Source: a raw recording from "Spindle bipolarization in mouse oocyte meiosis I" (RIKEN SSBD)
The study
The authors ask how mouse oocytes, which build spindles without centrosomes, organise a two-poled spindle in meiosis, and examine the role of kinetochores and of the antiparallel microtubule crosslinker Prc1.

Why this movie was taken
It is a control in a set that also includes oocytes after Prc1 RNAi, with or without siRNA-resistant Prc1. The record does not say exactly what the control received. It is one raw recording, not chosen for what it shows, and may be uneventful. The oocyte expresses EGFP-Map4 (microtubules, green) and H2B-mCherry (chromosomes, magenta). Left: confocal fluorescence, maximum projection of 11 planes 4 µm apart, so depth is lost. Right: transmitted light, middle plane only. 0.119 µm per pixel, field 53 µm; 181 frames about 4.99 min apart, 0 to 898.3 min. The stage at the first frame is not recorded. Whole-field jumps are probably re-centring by the microscope. Images are smoothed, gamma 0.8, with fixed contrast per channel for this movie alone, so a weak channel may show mostly background; bleaching is uncorrected. 23 frames are missing and black; the left panel is also black in the last usable frame.

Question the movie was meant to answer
How do microtubules and chromosomes behave over time in a control oocyte, for comparison with Prc1-depleted and rescued oocytes?

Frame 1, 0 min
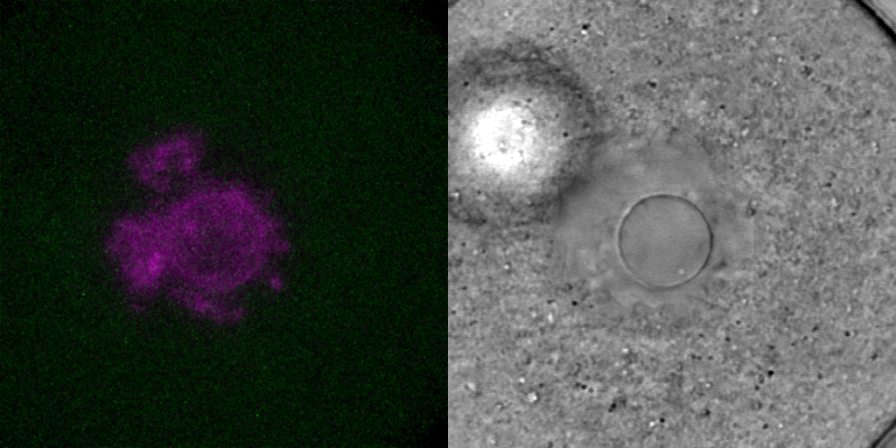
This is a mouse oocyte still in, or only just leaving, its prophase I arrest, with its meiotic spindle not yet built. The nucleus, or germinal vesicle, is the smooth, granule-free zone roughly 25 µm across in transmitted light, and it holds a sharp-edged nucleolus of about 11 µm. H2B-mCherry marks chromatin spread through this zone, as a rim around the nucleolus and looser patches, not as compact bivalents. The nuclear border is not crisp, so I cannot say whether the envelope is fully intact. EGFP-Map4 is faint and even, with no resolved asters or microtubule bundles. The bright sphere beside the nucleus is probably an oil droplet left by microinjection.

From other work, when arrest is lifted Cdk1 activity dissolves the nucleolus and envelope and condenses the chromosomes. Lacking centrioles, the oocyte gathers microtubules from many acentriolar organising centres and around chromatin, first into a ball, then into a two-poled spindle as motors and crosslinkers sort antiparallel fibres. The chromosomes align, and anaphase sends one set into a small polar body. The study asks how kinetochores and Prc1 help set two poles; this control should supply the normal sequence and timing for comparison.

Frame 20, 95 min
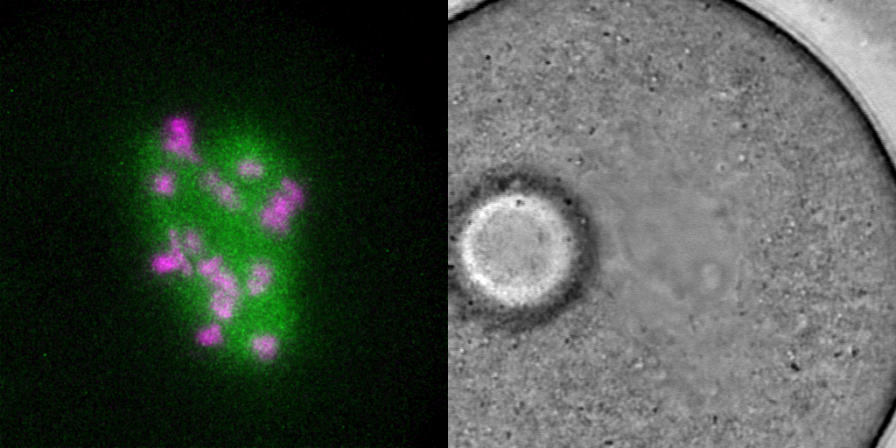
The oocyte has left prophase arrest and is assembling its spindle. The smooth nuclear border at 15 to 35 min shows that the envelope was still intact, so the soft edge I noted at 0 min was probably focus. From 15–25 min EGFP-Map4 marks a few microtubule clusters beside and over the nucleus, probably acentriolar organising centres, and by 45 min they sit close against the chromatin.

Envelope breakdown is quick. At 45 min the nuclear outline is still visible, though less regular, and the nucleolus remains; by 55 min both are gone, and H2B-mCherry tightens into compact chromosomes, some still ringed around the former nucleolus, with Map4 clusters flanking them. By 95 min those clusters have merged into one mass roughly 19 by 29 µm, and the chromosomes, probably bivalents, are scattered through it and along its edges. Cytoplasmic Map4 stays dim, so the rise reflects local microtubule assembly, probably driven by Cdk1 and chromatin-generated RanGTP, more than reporter build-up.

The mass is elongated, but it has no focused poles and its chromosomes form no plate, so two-poled order is not yet established.

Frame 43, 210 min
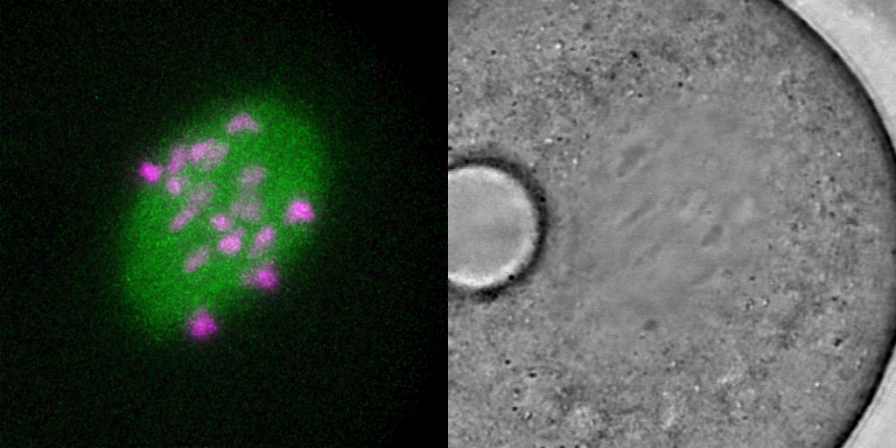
The oocyte is turning its microtubule mass into a two-poled spindle. At 115 to 135 min the Map4 mass is already elongated, about 34 by 21 µm, but the chromosomes lie as separate bodies along its whole length, many at its edge. By 165–185 min the mass is rounder, about 30 by 24 µm, with most chromosomes at its rim; it may have remodelled, or partly tilted in projection. From 190 min it lengthens again, on an axis turned by about 45°, reaching about 33 by 23 µm at 205–210 min. That is no longer than before, so the new order shows in the chromosomes rather than in length.

Most chromosomes now gather in a broad band across the middle, leaving Map4-rich ends mostly free: the stretch of axis holding 90% of H2B-mCherry falls from about 27 µm at 135 min to 19 µm at 210. In other mouse oocytes, kinesin-5 sorts antiparallel microtubules inside a ball-shaped spindle while chromosomes move along its surface to the rim of the future equator (PMC12457643), which fits this rim-to-band sequence. Crosslinkers such as Prc1 may help. Several chromosomes are drawn out parallel to the long axis, as are streaks in the granule-poor zone in transmitted light, suggesting aligned fibres pulling on bivalents. The poles remain broad, and a few chromosomes lag outside the band, so this is still prometaphase.

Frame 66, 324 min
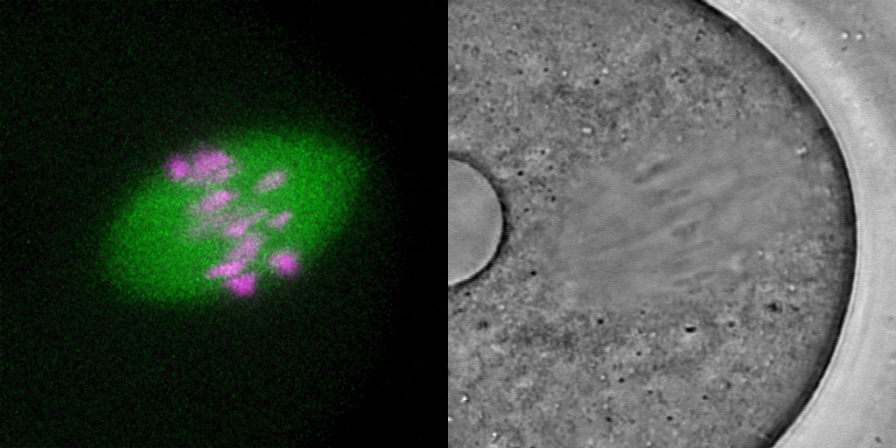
The oocyte is refining its two-poled spindle and has begun to carry it toward the cortex. The chromosome band tightens after 210 min, and from 220 to 259 min 90% of H2B-mCherry lies mostly within 10–14 µm of the spindle axis's length. Congression is not perfectly steady: at 264–274 min two to four bodies sit about 10 µm out toward both ends while the rest hold their band, and by 279 min they have rejoined it. These excursions suggest that some early kinetochore attachments were being released and remade, since attachments are unstable in meiosis I (PMC7363986); tilting may exaggerate them.

The band narrows to about 8 µm at 314 min and loosens slightly to about 10 µm at 324. By then the Map4 spindle is slimmer, about 33 by 18 µm, with a more tapered cortex-facing end. Its bivalents are still drawn out along the axis, with a few off the plate, so this is late prometaphase.

The spindle swings by about 30° in the image and its centre moves from roughly 27 to 20 µm from the nearest cortex, so the gap at its outer end closes from about 11 to 4 µm. Known formin-2-dependent actin forces probably drive this, preparing a small polar body, though oocyte rolling could contribute.

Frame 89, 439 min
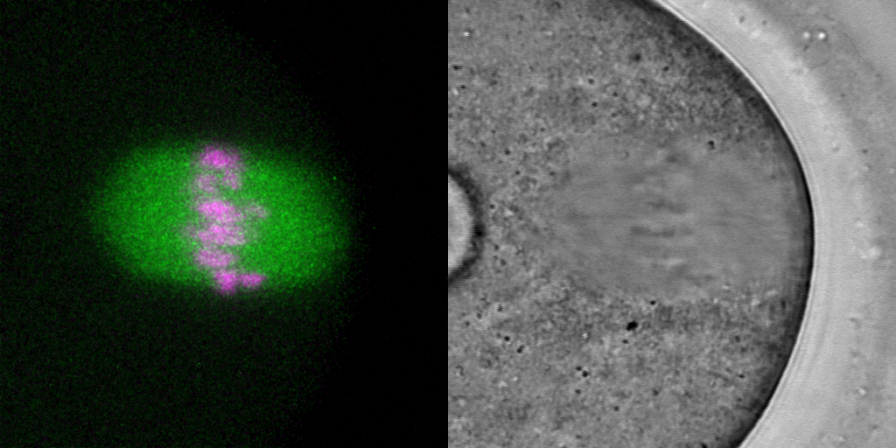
The oocyte has reached metaphase I or is very close to it, and its spindle stands almost perpendicular to the cortex. At 344 min the bivalents still spread over about 11 µm of the spindle's length, but by 359–364 min they have drawn into a plate about 8 µm deep. Through 439 min most H2B-mCherry stays within a 7–8 µm depth, with one or two bodies slightly off it. The plate persists, unlike the earlier band from which chromosomes strayed, so most kinetochore attachments are probably now stable and their opposing pulls balanced.

The Map4 spindle is a barrel about 31 by 17 µm with broad ends at 439 min, so the taper I noted at 324 min did not last. Its centre moves a few micrometres nearer the cortex after 399 min, bringing its outer end within roughly 2 µm of the surface, and the granules between them clear away. Actin-driven positioning probably continues, although whole-oocyte rotation could contribute.

Chromosome sets have not separated, so anaphase has not begun; the spindle checkpoint may still be restraining APC/C.

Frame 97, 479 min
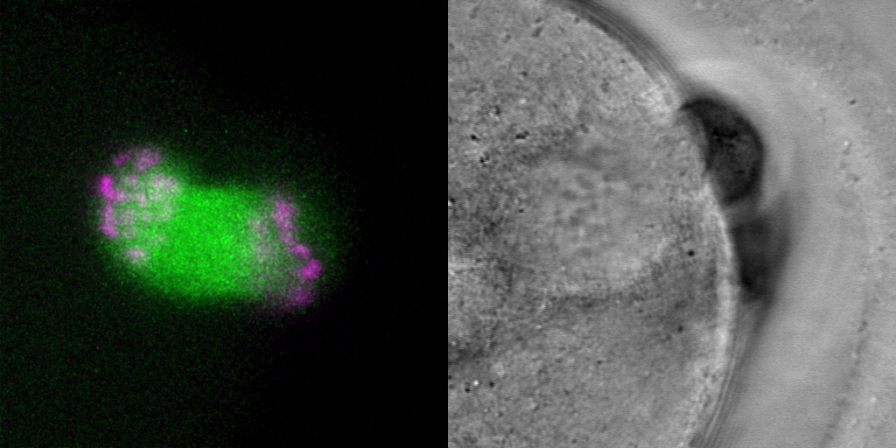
The oocyte has entered anaphase I, and its homologous chromosomes have been pulled into two sets. From 444 to 464 min the bivalents seem to scatter, but this is probably the plate turning face-on: a little over 20 bodies are resolved, close to the mouse's 20 bivalents, while the Map4 spindle foreshortens and brightens and transmitted-light streaks become spots. The droplet's changing appearance suggests that the whole oocyte rolls, though spindle rotation could contribute.

Anaphase probably begins between 464 and 469 min. In that one interval the H2B-mCherry bodies abruptly become smaller and rise to about 35 over almost the same area, as expected if homologues have just parted and the two sets overlap because the spindle still points toward the viewer. By 479 min the sets lie roughly 20 µm apart in projection, with no obvious laggard. From other work, APC/C activation frees separase to cleave arm cohesin and lowers Cdk1 activity. The brighter Map4 between the sets marks a dense central spindle, where Prc1 would be expected to bundle antiparallel microtubules.

The outer set overlies an out-of-focus lobe beyond the mid-plane cortex, probably the emerging polar body. The neighbouring dark lobe lacks H2B and remains unexplained.

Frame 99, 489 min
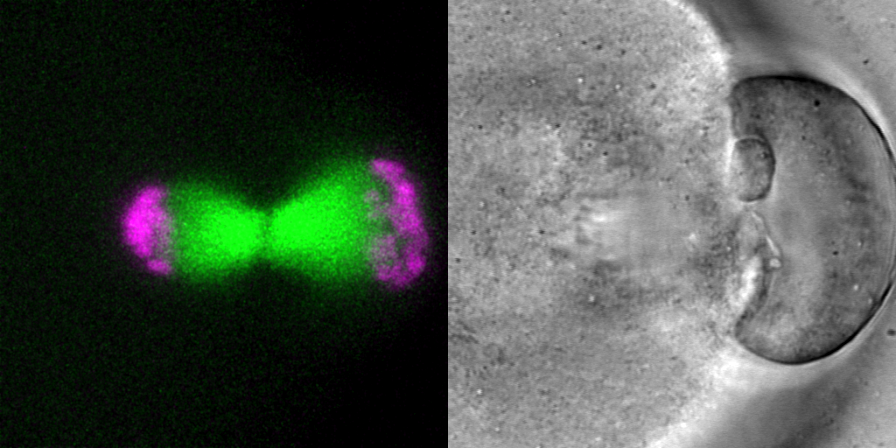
The oocyte has moved into late anaphase or early telophase I and is pinching off its first polar body. In ten minutes the homologue sets have gone from about 20 to 30 µm apart, though rolling of the spindle into the image plane may add to the apparent gain. No H2B-mCherry lags between them, so segregation looks clean.

The Map4 central spindle, a broad block at 479 min, is now an hourglass with a waist roughly 7 µm wide. That waist sits at the junction between the oocyte and a domed protrusion about 34 µm across, which contains the outer set. The cleavage furrow, probably a RhoA-driven actomyosin ring, is therefore likely compressing the microtubules.

A thin Map4-poor line crosses the waist. It is probably a forming midbody, where dense antiparallel overlap could exclude Map4; Prc1 is expected there but is not labelled.

The dark lobes at 479 min were probably parts of this polar body. Microtubules still bridge it to the oocyte, so abscission is not shown.

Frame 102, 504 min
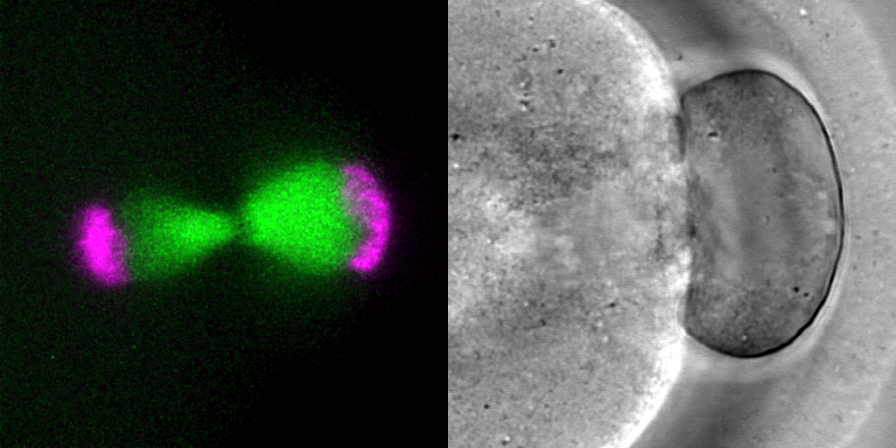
The oocyte is in telophase I: cytokinesis continues, and the homologue sets have almost stopped separating, at roughly 32 µm apart from 494 min onward, against 30 µm at 489 min. The Map4 waist tightens from about 7 to 3–4 µm and now coincides with the flat oocyte–polar body boundary, as expected if the contractile ring is still compressing the central spindle. The Map4-poor line has become a dim gap, which strengthens the midbody reading.

The two halves now differ. Map4 thins into a faint cone on the oocyte side but stays dense and rounded in the polar body. Microtubules are probably disassembling faster in the oocyte, perhaps ahead of meiosis II spindle assembly, though tubulin and reporter confined to a small cell may also favour the polar-body side.

Both sets look more compact, the outer one lying just beneath the polar body's far cortex. The polar body stays about 34 µm wide. The rounded bleb at its base leaves the mid-plane by 504 min, either resorbed or rolled out of view. Faint Map4 still crosses the neck, so abscission is not shown.

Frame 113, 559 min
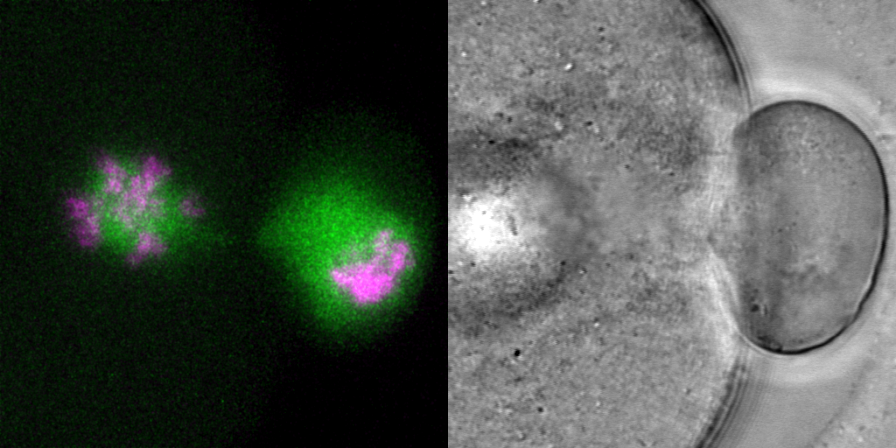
The oocyte is leaving telophase I and starting to build its meiosis II spindle, with no sign of an interphase nucleus between. Until 529 min the Map4 hourglass and compact chromosome sets persist. From 539 min the oocyte's set loosens, and by 559 min separate bodies, probably sister-chromatid dyads, spread over about 16 by 13 µm.

On the oocyte side, the Map4 cone thins by 549 min and is nearly gone at 559 min, when a faint Map4 ball about 12 µm across lies among the chromosomes. Microtubules are thus being lost from the central spindle and gathered around chromatin, probably as Cdk1 activity rises again and RanGTP supports assembly. No poles or plate are evident.

In the polar body, Map4 becomes diffuse while the chromosomes stay clumped, so the two cells are diverging. The Map4 bridge has almost vanished at the neck, but rolling could hide a remnant, and abscission remains unproven.

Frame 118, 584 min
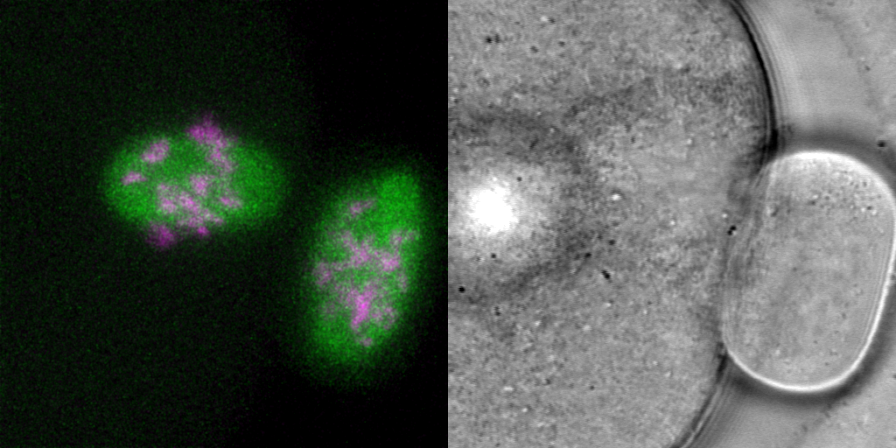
The oocyte is turning its microtubule ball into an early two-poled meiosis II spindle. EGFP-Map4 builds up while the ball grows to about 16 µm with dyads around its edge by 574 min, then lengthens to roughly 22 by 13 µm at 584 min. Most chromosomes now form a loose central band, leaving the cortex-facing end nearly free, with a few still toward the inner end: prometaphase. This took about 25 minutes from the faint ball. The meiosis I mass also lengthened early, but its chromosomes stayed spread along it and left its ends mostly free only about two and a half hours after envelope breakdown. Antiparallel sliding probably drives the lengthening, although turning may add apparent length.

The polar body follows rather than diverging, correcting my last note. Its chromosomes stay clumped until 564 min, loosen at 569 and stand apart by 579, while Map4 gathers into a 25 by 14 µm body. Cdk1 activity probably rises there too, but the small cell's shape may impose the elongation, so I cannot call it bipolar. The Map4 bridge is no longer visible; abscission remains unproven.

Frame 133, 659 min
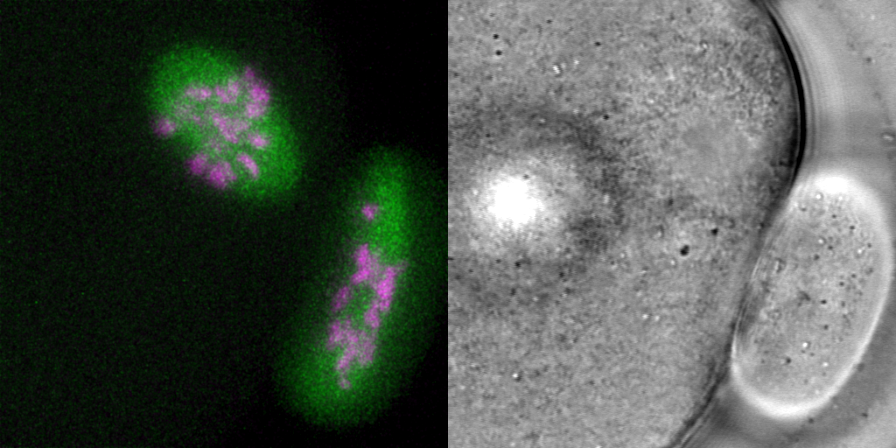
The oocyte is reorganising its meiosis II spindle and regrouping its dyads, but has not settled into metaphase II. The Map4 spindle shortens in projection from about 22 by 13 µm to about 17 by 15 µm at 609 min, when chromosomes appear spread around it. By 649 min it is again about 21 by 13 µm, on a new axis. This is probably mostly tilting, although temporary loss of bipolar order could look similar. At 659 min chromosomes form a band about 10 µm deep between two fairly free ends, with some drawn out along the axis, suggesting pulling by aligned fibres.

The spindle has turned from nearly perpendicular to oblique to the cortex and shifted several micrometres along it, though oocyte rolling could contribute. In other mouse oocytes it eventually lies parallel to the surface.

The polar body's chromosomes narrow into a 17 µm column along its long axis, with one apart. Map4 there fills much of the cell, so it probably includes unbound reporter, and no plate is evident.

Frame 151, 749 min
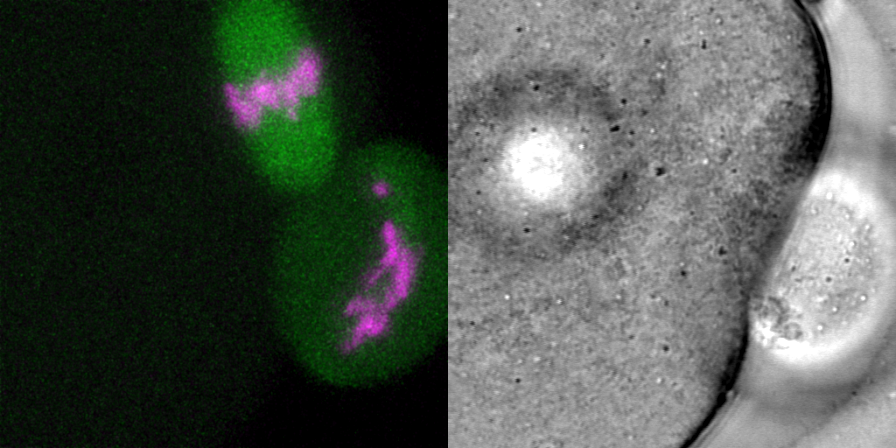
The oocyte has reached metaphase II, or is very close to it. Its dyads draw in steadily rather than suddenly: the H2B-mCherry band narrows from about 10 µm deep at 659 min to 6–7 µm at 719, then forms a plate 4–5 µm deep by 729 that persists at 749 min. Opposing kinetochore pulls are probably now balanced. The Map4 spindle lengthens to about 25 by 13 µm by 704 min, before its far end leaves the field, and it turns from oblique to more nearly parallel with the nearby cortex, though rolling may contribute. In other mouse oocytes, Emi2 would now restrain APC/C and hold this arrest.

The polar body diverges abruptly. It is still long and Map4-rich at 744 min, but one frame later, at 749, it has rounded from about 36 by 18 to 30 by 22 µm and its Map4 is dim and even, while its chromosomes stay condensed in a column with one apart. Its ordered microtubules have probably disassembled, perhaps as the cell begins to degenerate. Its projected Map4 total is about a quarter lower too, so rounding or reporter leakage probably adds to the dimming. Its chromosomes never formed a convincing plate.

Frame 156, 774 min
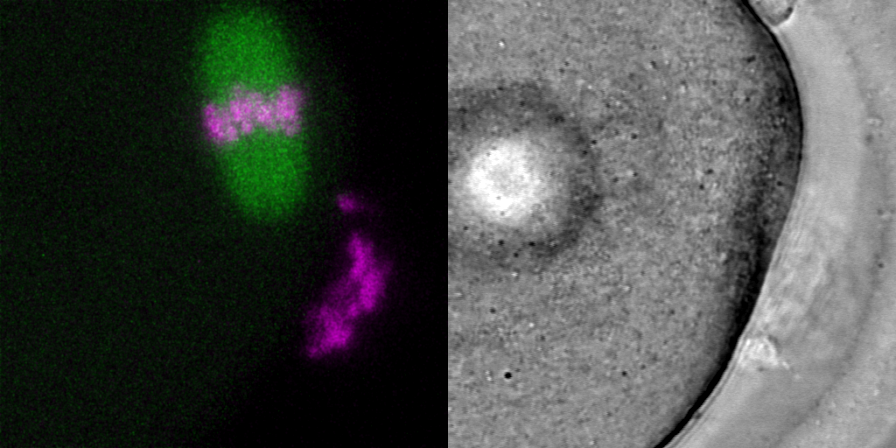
The first polar body has died by losing its membrane barrier, while the oocyte holds its metaphase II spindle. Diffuse EGFP-Map4 in the polar body falls by about half between 749 and 759 min, with no growth of its rounded outline, and is gone at 764. Its refractile body also fades, most sharply in that last step, leaving a faint ghost. Most H2B-mCherry stays in the condensed chromosome column, so this is not bleaching or drift out of focus: soluble protein has probably escaped through a leaking and then ruptured membrane, while chromatin-bound histone remained. Leakage may therefore already have contributed to the dimming I attributed mainly to microtubule loss at 749 min. First polar bodies often degenerate in mice; here the trigger is unknown, and light damage is possible.

The oocyte keeps its Map4, so the two cytoplasms were probably sealed apart, the best evidence yet for completed abscission. Its flattened cortex bulges outward as the polar body stops pressing on it. The spindle, about 25 by 12 µm, keeps a tight plate, consistent with metaphase II arrest.

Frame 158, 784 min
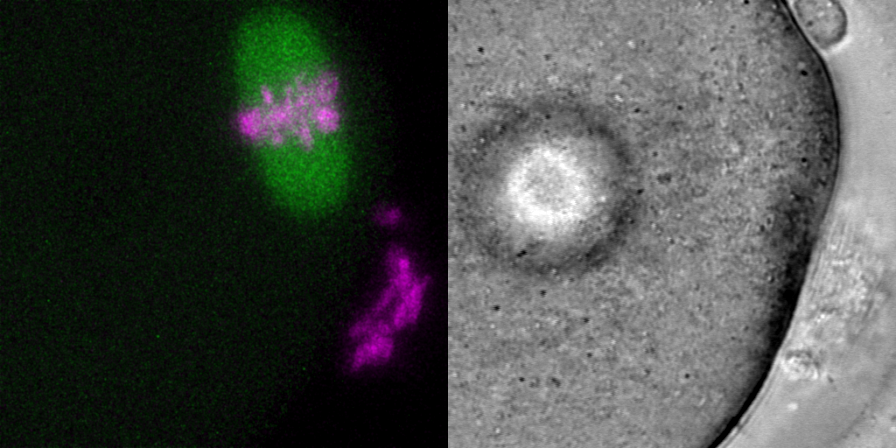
The oocyte is holding its metaphase II spindle, with no sign of anaphase. The EGFP-Map4 spindle keeps its size, about 25 by 12 µm, its broad ends free of chromosomes and its orientation roughly along the nearby cortex. The plate is slightly less tight: individual dyads now stand out as short rods along the axis, and the H2B-mCherry band deepens from about 5 to 6–7 µm. No two sets are parting, so sister chromatids probably remain joined, with unequal kinetochore pulls or a small tilt of the spindle explaining the looser edge. In other mouse oocytes, Emi2 restrains APC/C at this stage.

The dead polar body's chromosomes persist as a condensed column with one body apart, and Map4 does not return, which supports irreversible rupture over a passing dimming. Its cytoplasm remains only a faint, fibrous ghost beside the intact oocyte surface. The chromosomes, droplet and cortex mostly shift together, so that movement is probably drift or re-centring.

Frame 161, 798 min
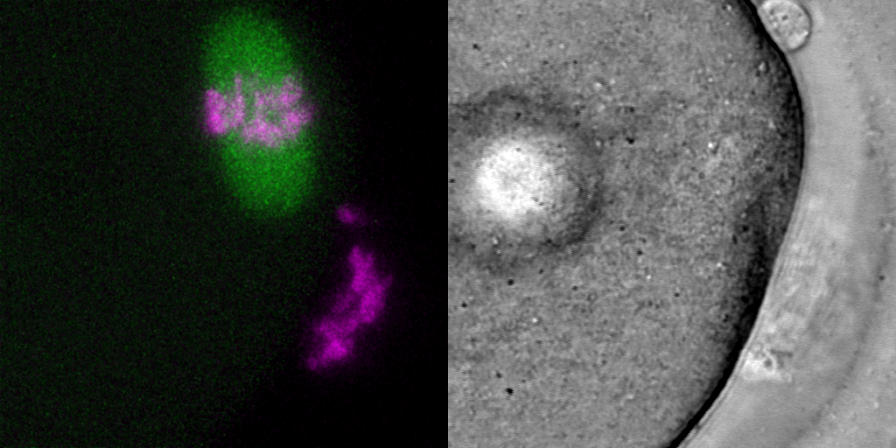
The oocyte is holding metaphase II, and its spindle shows no sign of starting anaphase. The EGFP-Map4 spindle stays about 25 by 12 µm, lies roughly along the nearby cortex and keeps both ends free of chromosomes. Its plate keeps loosening in projection: the H2B-mCherry band, an uneven row at 789 min, is about 8 µm deep by 798 min, with rods around a dimmer centre on one side. Because no two parallel sets emerge and the spindle does not elongate, this is probably a ring-like plate seen at a slight tilt, or dyads oscillating under unequal kinetochore pulls, rather than sister separation.

The dead polar body's ghost becomes smoother and fainter, suggesting that its remnants are dispersing, although a focus change could contribute. Its condensed chromosomes persist without recovering Map4. The oocyte's surface beside it stays smooth and continuous, while the dark zone now set inward from that edge is probably cortex curving out of the focal plane. Most of the movement is shared by the oocyte and the polar-body remnant, so it is drift.

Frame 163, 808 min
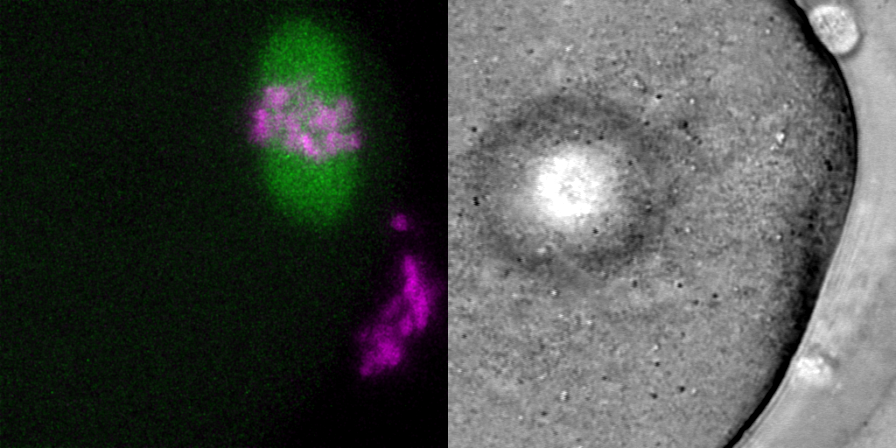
The oocyte is still holding metaphase II, and its plate has stopped loosening. The H2B-mCherry band stays about 7–8 µm deep, while its dyads rearrange: the ring-like gap at 798 min has closed by 803 min, and by 808 min separate bodies form a more even, slightly slanted band. The EGFP-Map4 spindle remains about 25 by 12 µm with chromosome-free ends, and no two sets part. The earlier spread was therefore probably a change of viewing angle or small dyad oscillations on dynamic kinetochore fibres, not the first step of sister separation. The droplet shifts slightly further than the spindle and changes in appearance, so a slight roll or focus change is plausible.

The dead polar body's chromosomes stay condensed and Map4-free, while its cytoplasmic ghost fades further, leaving a small refractile remnant against the oocyte. The oocyte's intact surface and retained Map4 show that its own barrier still holds. Most other displacement is shared drift.

